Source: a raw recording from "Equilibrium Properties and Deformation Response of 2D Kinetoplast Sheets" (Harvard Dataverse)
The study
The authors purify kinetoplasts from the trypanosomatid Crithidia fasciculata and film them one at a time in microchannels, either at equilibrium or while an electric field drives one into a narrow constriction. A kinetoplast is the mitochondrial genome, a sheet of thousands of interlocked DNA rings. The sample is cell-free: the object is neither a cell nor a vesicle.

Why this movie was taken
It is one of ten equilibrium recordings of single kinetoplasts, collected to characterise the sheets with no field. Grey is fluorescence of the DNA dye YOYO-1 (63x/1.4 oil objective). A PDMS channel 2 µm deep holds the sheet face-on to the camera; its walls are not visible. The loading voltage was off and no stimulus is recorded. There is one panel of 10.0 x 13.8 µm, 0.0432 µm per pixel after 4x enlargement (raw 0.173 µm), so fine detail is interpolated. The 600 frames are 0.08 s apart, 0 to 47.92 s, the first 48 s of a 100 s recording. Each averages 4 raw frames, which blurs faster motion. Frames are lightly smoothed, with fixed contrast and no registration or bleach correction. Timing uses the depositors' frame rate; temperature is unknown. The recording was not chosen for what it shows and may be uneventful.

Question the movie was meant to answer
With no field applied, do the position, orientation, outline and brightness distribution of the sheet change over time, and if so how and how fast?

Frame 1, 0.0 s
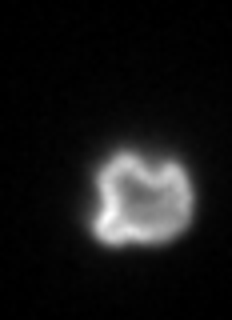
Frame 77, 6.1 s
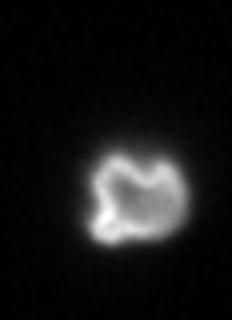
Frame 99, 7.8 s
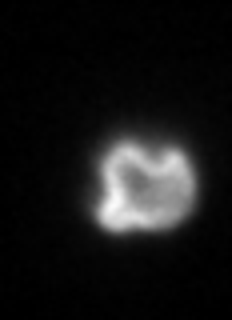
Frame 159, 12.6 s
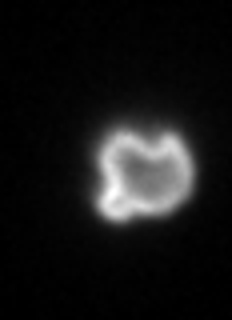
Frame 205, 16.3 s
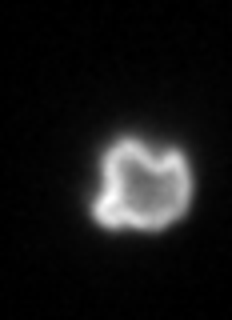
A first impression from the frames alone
Orientation looks confined for 26 s, then hops to a second basin about 60 degrees away. Seen: my by-eye lobe-line angles stay in a window of about 25 degrees until about 26 s. They move between about 26 and 31 s to a new mean, then rock within about 35 degrees of it. Before 26 s, angle changes between sheet frames about 1.4 s apart are already about as large as the total spread allows, so longer waits add little. Inference: free rotation at the summary's 0.013 rad²/s should spread by nearly 50 degrees rms in 26 s. Staying within 25 degrees would be very unlikely. This challenges the summary's claim that plain Brownian motion accounts for the turning. A weak orienting torque from wall contact, residual flow or a channel feature could produce it. Alternatively, much of the fast rocking is shape flexing and true rotation is slower. The centre still wanders by about a micrometre meanwhile, so a fixed tether is a poor explanation.

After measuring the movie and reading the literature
DNA sheet held its heading, then turned 65°
In one of four recordings, a floating sheet of interlocked DNA rings kept its heading within 25 degrees for 26 seconds and then turned about 65 degrees in roughly 5 seconds; the quiet spell is longer than free random turning usually gives, but one case among four cannot show that anything was holding it.

A kinetoplast held face-on in a 2 um channel should turn at random. The first reader saw this one hold its heading for 26 s and then swing to a new one. What counts against a cause comes first: 0 of 3 sister sheets show it, the rate-free mean-reversion test is not significant after scanning (p = 0.19), and the second 'basin' is indistinguishable from free rotation (p = 0.32).

The description itself holds. Outline registration gives a heading range of 24.6 deg over 0-26 s (sd 6.0), a swing of about 63 deg by 31 s, then a mean 65 deg away with a range of 37 deg. The tracker errs by under 0.1 deg on synthetic turns. Outline sectors turn together, so this is mainly rotation, not flexing, although sub-second agreement is looser (0.49-0.98). Mean squared angle flattens after about 2 s, imperfectly.

Is it more than chance? That depends on the turning rate assumed. With the movie's averaging and doubled frames imitated, a window this quiet has P = 0.0005 at the whole-movie rate of 41 deg2/s, 0.0035 at 32 (turn left out) and 0.04 at the stretch's own 22. Letting each window set its rate and allowing for the choice of window length gives 0.005-0.024, or roughly 0.02-0.1 for four movies. That is suggestive only. Averaging and doubling did not create the pattern; choosing a 48-s excerpt and one stretch makes it look more special.

Three accounts remain. Chance is the simplest. A changing rate fits the 22, 117 and 48 deg2/s seen but still keeps the first 26 s this narrow only with P = 0.006. A soft spring matches the curve within 7% at four lags but misses by 16-25% at three others. The mean-reversion test would miss such a spring about half the time, so its failure does not exclude one. A tether is not supported, and place alone does not set heading. A brief flow during the turn is possible.

A small lasting outline change accompanies the turn, but fixed optics could produce it.

The record says nothing on turning and the paper could not be opened. The nearest paper opened follows points inside kinetoplasts, not whole-sheet heading. Seen: one quiet stretch and one turn in 1 of 4 movies. Untested: any torque, contact or flow. The unseen 52 s and six further recordings would decide.

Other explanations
1. Plain Brownian rotation, chance quiet spell picked out afterwards, about 0.5. For: 3 of 3 sisters fit; variance ratios ordinary in 4 of 4 (single P 0.08-0.70); largest 5.2-s turn, 67 deg, has P = 0.08; at the stretch's own rate of 22 deg2/s the scan P is 0.04. Against: P 0.0005-0.0035 at the whole-movie rates.
2. Turning rate changing with time (drag or sticking), no preferred angle, about 0.2. For: rates 22, 117, 48 deg2/s; post/pre variance of 0.48-s steps 2.7 (P = 0.002); a shift of 65 deg or more is then ordinary (P = 0.16). Against: with those rates the first 26 s stays this narrow with P = 0.006 (not scan-corrected); 0.16-s steps barely differ (1.1, P = 0.28), 0.32-s steps 1.4 (P = 0.09).
3. Restoring torque, 0.2-0.25. A spring of sd 6 deg at 41 deg2/s predicts MSAD 22, 37, 48, 65, 70, 71, 72 deg2 at 0.32, 0.64, 0.96, 2, 3, 4, 6 s; observed 21, 31, 46, 69, 85, 70, 90. Within 7% at four lags, off by 16-25% at 0.64, 3 and 6 s. At the stretch's own 22 deg2/s it predicts too little at short lags.
4. Flexing mistaken for turning, below 0.05, though it may inflate the shortest-lag rate.
5. Point tether, below 0.05: in 0-26 s no body point moves appreciably less than the centre; a pivot during the turn fits no better than chance (P = 0.18).
6. Heading set by place, about 0.05: the same places (within 0.25 um) before and after differ by 66 +/- 12 deg. Against this dismissal, raw angle-position correlations are -0.68 (x) and -0.76 (y), expected when both drift slowly.
7. Brief flow during the turn, about 0.1: centre drift about 0.2 um/s against 0.02-0.09 otherwise.
8. Tracking, averaging, doubling or excerpting: below 0.03 for the heading trace; excerpting does affect how special it looks.
Categories overlap.

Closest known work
Nearest opened: PMC12604670 (passages). It tracks quantum dots on kinetoplasts; displacement about the network centre is subdiffusive and plateaus at t > 10 s. Same: bounded motion of kinetoplast material in solution. Different: internal segments, not whole-sheet heading; no heading hops in the passages read. Left as possibly new: one sheet's heading flattening within about 2 s for 26 s, then turning.
PMC6955370 (source): not openable.
PMC7810991 (keyword search only): kinetoplast condensation; no match for rotation, orientation or fluctuation.
PMC8367964 (passages): disk in a vibrated box, bimodal rotation from rolling on the walls; driven, not thermal.
PMC12198726 (not opened, abstract opening): simulated Janus particle near a wall with orientation-dependent surface forces; a lead only.

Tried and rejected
Flexing as the source of the rocking. Free rotation plus flexing fitted to the trace: no gain over free rotation in M66, the fit collapsed onto it, with scan P 0.0056 at about 29 deg2/s. Segment-wise spring fits on 0.32-s blocks: log-likelihood gain of 4.2 for 0-26 s but only 1.9 for 31-48 s, and the 26-31 s fit is not a spring. Fixed pivot. Position-set heading. Pooled long-lag slowdown over four movies: P = 0.18-0.40. Outline change as proof of a contact switch: not separable from optics. Earlier null simulations ignored frame averaging and doubling; repeated with them, conclusions held. Compression.avi not opened (driven). Unseen: the last 52 s and six sister recordings.

